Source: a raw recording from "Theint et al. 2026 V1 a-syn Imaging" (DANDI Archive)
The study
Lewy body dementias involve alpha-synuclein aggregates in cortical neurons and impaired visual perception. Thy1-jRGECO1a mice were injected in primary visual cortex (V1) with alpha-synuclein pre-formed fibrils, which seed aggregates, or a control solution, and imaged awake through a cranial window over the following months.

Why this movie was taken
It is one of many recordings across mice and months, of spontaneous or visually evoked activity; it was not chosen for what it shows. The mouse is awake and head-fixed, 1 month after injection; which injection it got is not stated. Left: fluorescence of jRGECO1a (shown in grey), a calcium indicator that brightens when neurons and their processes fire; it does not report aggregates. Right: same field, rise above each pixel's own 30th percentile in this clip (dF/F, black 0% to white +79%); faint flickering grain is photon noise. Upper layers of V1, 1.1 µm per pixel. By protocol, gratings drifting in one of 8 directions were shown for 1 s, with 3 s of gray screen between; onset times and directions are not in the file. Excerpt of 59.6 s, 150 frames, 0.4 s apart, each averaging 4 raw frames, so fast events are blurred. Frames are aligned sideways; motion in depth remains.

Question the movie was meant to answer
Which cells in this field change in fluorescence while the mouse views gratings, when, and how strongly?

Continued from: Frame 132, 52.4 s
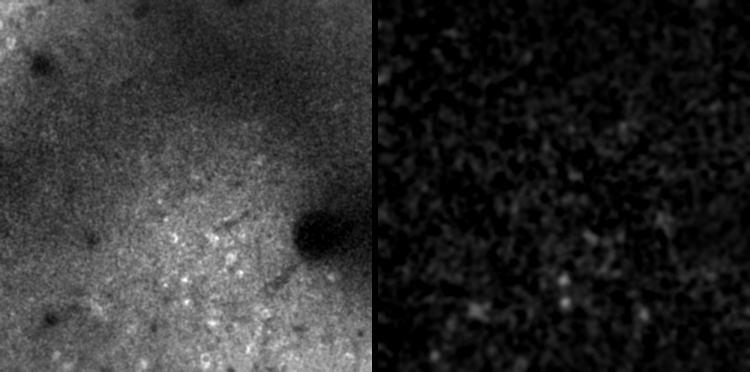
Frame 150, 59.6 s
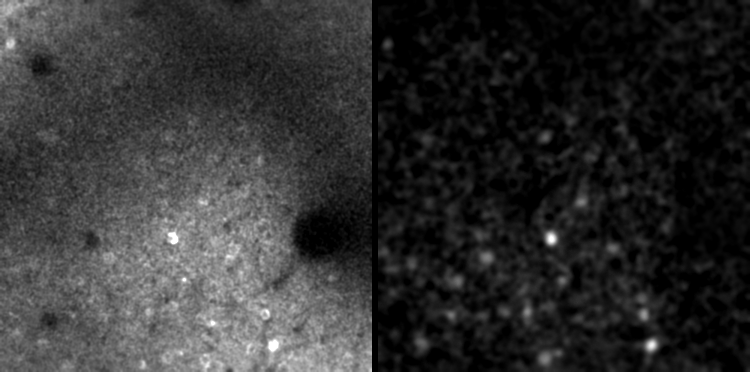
V1 goes nearly silent, then regains two rounds of shared activity with mostly different pyramidal cells. The left-central neuron rises briefly to about 43% at 52.8 s as neuropil reaches baseline. At 53.6 s only the soma just below the large vessel is strong. It stands out again at 58.0 s, the darkest frame so far, as it did in earlier dark frames, so it probably comes into focus when the tissue shifts.

Neuropil jumps to about 8% at 54.0 s and stays raised to 54.8 s, when three lower-edge somata lead, with weaker ones left-central and upper left. A second lift at 55.6 s brings a different lower-edge cell and two central ones. Most bursts are gone by 56.0 s and neuropil reaches baseline at 56.4 s. During this quiet, a soma left of the large vessel flares alone at 57.6 s.

Neuropil lifts again at 58.8 s, to about 7%, dips and is near 4% at 59.6 s, mainly in the lower half. The left-central neuron, already a partial ring with little rise at 57.2 and 58.4 s, flares and probably burst; a lower-right cell, not clearly in view before, is less certain.

Lifts starting near 50.0, 54.0 and 58.8 s fit the grating cycle. Grating drive on sparse, shifting ensembles is now well supported in timing but cannot be tied to single trials without onset times; direction tuning and any fibril effect cannot be read here.

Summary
Thy1-jRGECO1a reports calcium entering mostly pyramidal neurons of upper-layer V1 when they spike, while neuropil reflects pooled dendritic and axonal activity. This cortex fired sparsely, with usually one to ten somata strongly raised and the set often changing within a second. The opening frame had the highest neuropil of the clip (about 18%) and more than ten raised somata. Later, neuropil swung between baseline and 6 to 10%, rising near 2.0, 6.4, 14.8, 18.4, 21.6, 25.2, 29.6, 34.0, 38.0, 42.0, 45.6, 50.0, 54.0 and 58.8 s; only a rise near 10 s was not clear. About 4.0 s is its dominant period, the length of the grating cycle, and more somata are raised when neuropil is. Two recordings without gratings show no such rhythm. One left-central neuron, the second cell of the opening trio, burst at 0.4–0.8, 2.0, 20.4, 25.2, 28.8, 32.8, 34.4, 38.4, 43.6–44.8, 50.4–51.2 and 59.6 s. The rhythm is not purely neuronal: fine tissue texture away from active cells changes on the same 4 s period and with field brightness, so movement in depth probably deepens the troughs and shapes the rises.

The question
Partly answered. The movie shows which somata changed and when, and that the population changes recur with the grating cycle, but not which single changes gratings caused. The clearest responder is the left-central neuron, above 60% in 20 of 150 frames, against seven for the next cell, and often near the +79% display limit, so its true peak is unknown. The lower-right corner cell is raised about as often but less strongly. Other cells reached 70 to 79% once or twice, such as the trio's first and third cells, a soma left of the large vessel (9.6 s), one to the left-central neuron's right (46.0–46.4 s) and several lower-edge cells (20.0, 31.6, 50.4, 54.8 s). Neuropil changes were much weaker. Depth motion makes cells that enter or leave the raw view unreliable; the soma just below the large vessel brightens mainly when the rest of the field is dark. Without onset times, direction tuning cannot be read, and the injection is unknown.

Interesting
1. The left-central neuron bursts to near the display limit far more often than any other cell, yet its bursts hold no fixed phase in the 4 s cycle. It may be broadly tuned with variable delay, intrinsically excitable or driven by arousal. Repetition is well supported, cause is not. Align its events to grating onset and direction, compare with gray-screen recordings, and follow it across months.

2. Some strong somatic bursts occur with little neuropil signal (9.6, 28.8, 49.6 s), and others with a second neuropil rise 1.6 s after the first (43.6 s). Local or recurrent input, or response to grating offset, could drive them. I am moderately sure of the mismatch, given depth motion. Faster imaging with neuropil subtraction and stimulus times would test it.

3. Field brightness and fine tissue texture share the 4 s period, here and in two other grating recordings but not in two without gratings. The animal may move or change arousal with each grating, shifting the brain, or the texture change may be activity in unresolved dendrites and axons. Evoked small body movements can themselves alter V1 activity, as shown for sounds (PMC9905016), and depth shifts of several microns are known in awake mice (PMC7318612). I am fairly sure of the shared rhythm, unsure of its cause. Record running, face and pupil, add a calcium-insensitive fluorophore, and image several planes.

